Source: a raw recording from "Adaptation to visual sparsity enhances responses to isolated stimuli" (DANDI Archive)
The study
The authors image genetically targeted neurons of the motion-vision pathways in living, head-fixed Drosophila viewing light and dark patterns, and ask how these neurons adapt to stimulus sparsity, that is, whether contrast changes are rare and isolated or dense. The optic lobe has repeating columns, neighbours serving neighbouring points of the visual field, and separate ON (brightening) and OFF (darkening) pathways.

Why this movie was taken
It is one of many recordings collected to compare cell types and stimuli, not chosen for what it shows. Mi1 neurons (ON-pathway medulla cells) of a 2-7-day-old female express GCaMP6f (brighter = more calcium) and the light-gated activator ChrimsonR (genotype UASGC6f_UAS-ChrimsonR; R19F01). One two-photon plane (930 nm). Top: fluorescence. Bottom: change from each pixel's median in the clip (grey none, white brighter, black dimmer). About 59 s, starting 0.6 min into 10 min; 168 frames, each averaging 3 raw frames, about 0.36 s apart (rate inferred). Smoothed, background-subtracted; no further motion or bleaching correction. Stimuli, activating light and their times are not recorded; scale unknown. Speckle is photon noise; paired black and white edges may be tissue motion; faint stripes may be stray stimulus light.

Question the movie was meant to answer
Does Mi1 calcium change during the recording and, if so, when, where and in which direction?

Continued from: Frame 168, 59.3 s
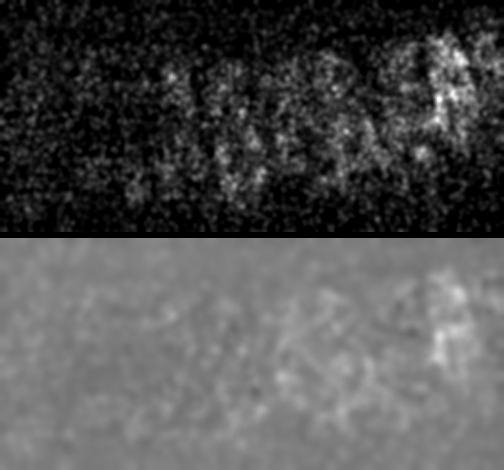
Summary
Mi1 neurons carry the ON signal through the medulla, one cell per column. In other work, brightening lowers L1 glutamate release, which helps free Mi1 from inhibition. Mi1 keeps its ON responses when its own glutamate-gated chloride channel is lost, so parallel and GABAergic inhibition share the task (PMC6845231). Calcium then enters its arbors, and Mi1 excites T4.

Here Mi1 calcium fell from a raised state at 0.0-0.7 s, then cycled through several patterns. Nearly all columns rose together in short pulses at 1.8, 40.8 and 57.9 s, and for about 1-1.5 s from 15.3, 24.9 and 54.3 s. Activity swept toward the far end at 7.1-8.9, 38.0-39.4 and 46.2-47.9 s, and the opposite way at 16.0-17.8, 27.7-28.8 and 55.0-56.8 s, each taking about 1-1.8 s. Mid-band and far columns fell below their medians around 3-5, 10-11.5, 19-21, 29.5-31, 42-43 and 49-51 s, and small local responses appeared between, for example at 13-15, 22-24, 33.5, 36 and 53 s. Moving bright edges or bars and larger brightenings probably drove the large rises; the low states could be dark-driven inhibition or rest. Strong responses persisted late in the clip.

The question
Yes: the movie clearly answers that Mi1 calcium changes in both directions, repeatedly and in identifiable columns. The far-end cluster is high at 0.0 s, near median at 9.2 s, among the most active at 47.6 s and partly raised at 59.3 s. The six sweeps show neighbouring columns rising and falling in order while their arbors stay in place, which excludes bleaching and tissue drift as main causes. The falls are less certain, because "below median" may only mean rest. The cause is answered only partly, since no stimulus record is given. Ordered columns favour visual drive, and a Mi1 recording without Chrimson shows the same succession of short pulse, low state, sweep, broad rise and reversed sweep at matching times after recording onset, so Chrimson is not needed for either sweeps or broad rises, though a contribution is not excluded. Adaptation to sparsity is not answered.

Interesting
1. Mi1 activity from 0 to about 18.5 s recurs 39.1 s later, with sweep peaks in most columns about 0.8-1.1 times the first, but at 57.9 s the band rises where it was falling low at 18.8 s. A repeated stimulus segment with a changed continuation is likely; altered circuit state is possible. I am confident of both the repeat and the break, less of the reason. Recovering the stimulus record and correlating column traces over the full 10 min would test it.

2. Mid-band and far-end columns drop below median between episodes, whereas starting-end columns hardly do. This could reflect stronger inhibition, or merely dim starting-end columns whose medians already lie near rest. Confidence in the difference is moderate, in its cause low. Measure a uniform-grey baseline, then block glutamate- and GABA-gated chloride channels together, because removing the glutamate-gated channel from Mi1 alone leaves its ON responses.

3. Extreme far-edge arbors take part in the sweeps, last when activity runs toward them (8.9, 39.1 and 47.9 s) and first when it runs away (16.0, 27.7 and 55.0 s), yet barely join the broad rises. Their receptive fields may lie outside the area that brightens, or surround inhibition may cancel large stimuli there. Confidence is moderate for the pattern, low for the cause, given tissue movement. Map receptive fields with noise stimuli and compare bars with flashes after motion correction.

